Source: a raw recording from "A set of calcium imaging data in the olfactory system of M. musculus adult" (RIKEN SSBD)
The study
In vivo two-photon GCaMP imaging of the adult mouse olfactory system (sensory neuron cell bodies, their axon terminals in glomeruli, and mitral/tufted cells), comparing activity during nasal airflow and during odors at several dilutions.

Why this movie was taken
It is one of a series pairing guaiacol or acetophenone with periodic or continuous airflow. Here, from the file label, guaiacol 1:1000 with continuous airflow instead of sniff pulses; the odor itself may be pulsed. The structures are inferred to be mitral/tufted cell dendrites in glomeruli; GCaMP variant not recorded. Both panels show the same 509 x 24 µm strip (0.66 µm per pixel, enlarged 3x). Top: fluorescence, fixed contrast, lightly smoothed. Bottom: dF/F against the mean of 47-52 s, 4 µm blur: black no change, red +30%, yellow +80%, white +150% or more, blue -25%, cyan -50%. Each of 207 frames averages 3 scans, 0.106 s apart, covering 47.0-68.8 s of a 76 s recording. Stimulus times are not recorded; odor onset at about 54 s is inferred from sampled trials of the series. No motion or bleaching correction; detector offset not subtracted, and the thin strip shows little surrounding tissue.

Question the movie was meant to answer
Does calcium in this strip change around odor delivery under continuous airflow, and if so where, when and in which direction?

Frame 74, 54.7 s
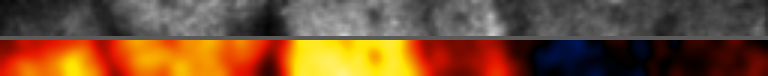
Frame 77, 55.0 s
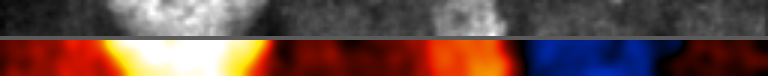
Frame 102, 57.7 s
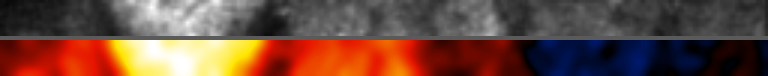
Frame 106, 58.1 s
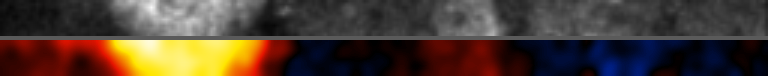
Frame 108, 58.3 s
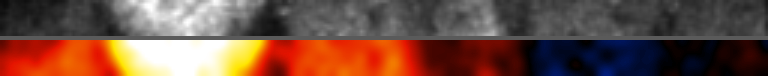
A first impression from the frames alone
A slow negative drift may span odor and post-odor periods, carrying one glomerulus from excitation into lasting suppression. Seen: calcium reaches about +45-50% near 55.0 s, then falls to about +13% by 57.7 s, near zero at 60.0 s, about -5% at 61.3 s, -14% at 63.6 s and -20% near 66.4 s, then plateaus to the end. It is already at baseline between bursts before the last one ends, and the last burst brings no obvious step. Inference: the suppression may not be triggered by odor offset. A slow inhibitory or adaptive process may start during guaiacol and be masked by excitation at first. Known: GABA-B and dopamine inhibition of sensory terminals and sensory-neuron adaptation are slow candidates, and many sensory neurons also respond to airflow, so tonic airflow input could be what is lost. The notes record both phases but not the idea of one process with an early start.

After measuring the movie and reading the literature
Odor-excited glomerulus slides into lasting suppression
In three of three recordings with the odor guaiacol, one spot in a mouse's smell centre lit up, faded while the odor was still on, and ended about 24-31% dimmer than before for as long as the movies run, but only in the one recording with sniff-like airflow was it clearly below its starting level before the odor stopped.

A glomerulus is a knot where sensory axons sharing one receptor meet mitral and tufted cell dendrites. Guaiacol, in pulses for about six seconds, raises calcium in the ring-like one studied here; the rise fades while the odor continues, and the signal ends well below its starting level. This happened in three of three guaiacol movies (-24, -30 and -30%) and in 18 of 18 sub-regions. It did not last in either acetophenone movie, where the same glomerulus dips for about three seconds after the odor and recovers.

Averaging three scans per frame cannot create a change lasting seconds, and the blur and fixed contrast cannot confine it to one glomerulus. The excerpt does hide recovery after 68.8 s. Position and texture are stable, and scattered light moves the crossing by less than half a second. Bleaching does not fit, since most neighbors do not dim, though in the periodic-flow movie the strongly excited left glomerulus also ended 25% low.

The first reader proposed that one slow suppressive process begins during odor. The test that would settle it, changing odor duration, is not available. The evidence is one of three. With periodic airflow the glomerulus is below baseline three seconds before the last pulse in six of six sub-regions, and its sniff peaks become smaller than in clean air while guaiacol is still arriving. An offset trigger alone cannot explain that. With continuous airflow, including the movie at hand, none of twelve sub-regions is below baseline in the last odor cycle, and one trial is still 21% above it. There, models with fast-ending excitation prefer suppression starting at or after offset; models in which excitation fades over 2-3 seconds allow an early start.

The reader also saw no step at offset. That is so in one of three guaiacol movies. The other two have an added fall of 6% and 11%, small beside the 29-37% steps in the same glomerulus under acetophenone, but beyond correlated noise. The break scan is not selective for offset, so these values should be read loosely.

What causes the dimming is untested. In the periodic movie sniff-locked modulation fell from 29% to 13% and partly returned to 21%, which suggests reduced incoming drive, through sensory-neuron adaptation or presynaptic inhibition. Two processes remain possible, because peaks shrink during odor while troughs fall mainly afterward.

The nearest work opened, PMC8059884, already describes glomeruli with excitation and suppression and links calcium suppression to reduced glutamate; PMC4585128 describes lasting sensory adaptation. What remains is a repeated, odor-specific example in one glomerulus of one field, with dimming of at least eight seconds. The presumed source paper could not be read and may already show it.

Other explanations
1. Excitation that simply adapts toward zero, then offset-triggered suppression. For: preferred in 85 and 86 with fast-ending excitation; significant added step near offset in 86 and 87. Against: 87 is below baseline about 3 s before the last burst; the steps are 3-6 times smaller than in the same ring under acetophenone in 86 and 87, and absent in 85. About 0.35 for the continuous-flow trials; excluded as the whole story in 87.
2. Two processes, one during odor (loss of sniff peaks) and one mainly after it (falling troughs). For: peaks and troughs behave differently in 87. About 0.4, not mutually exclusive with the others.
3. GABA-B, dopamine or lateral inhibition. Not separable from receptor-cell adaptation here. Neighbors G4 and G5 are not lowered late, against a broad field of inhibition. Untested.
4. General post-odor loss of airflow response in odor-excited glomeruli. For: the strong left glomerulus also ends 25% low in 87. Against: it is unchanged late in 85 and 86 (0 and -2%), while the ring falls there too.
5. Focus, drift, bleaching, offset, scatter: tested and not the main cause; under 0.03.

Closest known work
Nearest, PMC8059884 (opened): glutamate and calcium imaging in mitral/tufted dendrites, with adapting, suppressed and biphasic (excited and suppressed) responses; biphasic in 26 of 748 glomerulus-odor pairs. Calcium suppression was nearly always accompanied by reduced glutamate, with sensory adaptation among the proposed causes. Same: excitation and suppression in one glomerulus, plausible loss of drive. Differs: suppression there was scored to 0.5 s after offset; here it lasts at least 8 s, with pulsed and continuous flow compared in the same glomerulus. What is left as new is that example, not the principle.
PMC4585128 (opened): a 30 s odor weakens later glomerular responses for minutes, attributed to sensory-neuron adaptation. Differs: tests later pulses, not baseline.
PMC8369031 (opened): adaptation review; no matching trace in the passages read.
PMC7335155 (opened): receptor-level antagonism; does not address post-odor time course in the passages read.
PMC3610170, PMC8275716, PMC4219419, PMC8127944 (opened): no match in the passages read.
PMC11908152: search listing only, not opened.

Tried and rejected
Measurements against the reading: (a) 85 is +21% in the last odor cycle and crosses baseline after offset; (b) 0 of 12 sub-regions in 85/86 are below baseline in the last odor cycle; (c) a step near offset is significant in 2 of 3 guaiacol movies (86, 87); (d) an onset-started slow term with fast-ending excitation fits worse than an offset start in 85 and 86 (BIC -1058 vs -1131 and -1258 vs -1306); (e) in 87 troughs fall mainly after offset; (f) in 87 another glomerulus also dims by 25%; (g) the ring dips transiently after acetophenone too.
The break scan also prefers breaks of either sign at other times (for example 58.5 s in 85, 58 s in 86, 66 s in 87), so a single exponential is only an approximate shape and step p-values are conditional on it.
Rejected artefacts: drift, focus, saturation, dark offset, scatter, repeated frames, bleaching. My earlier statement that only this glomerulus falls holds for 85 and 86, not 87.
Not testable: recovery after 68.8 s, trial order, variable odor duration, reference channel. The free-decay fit reached its 3 s limit in 85.

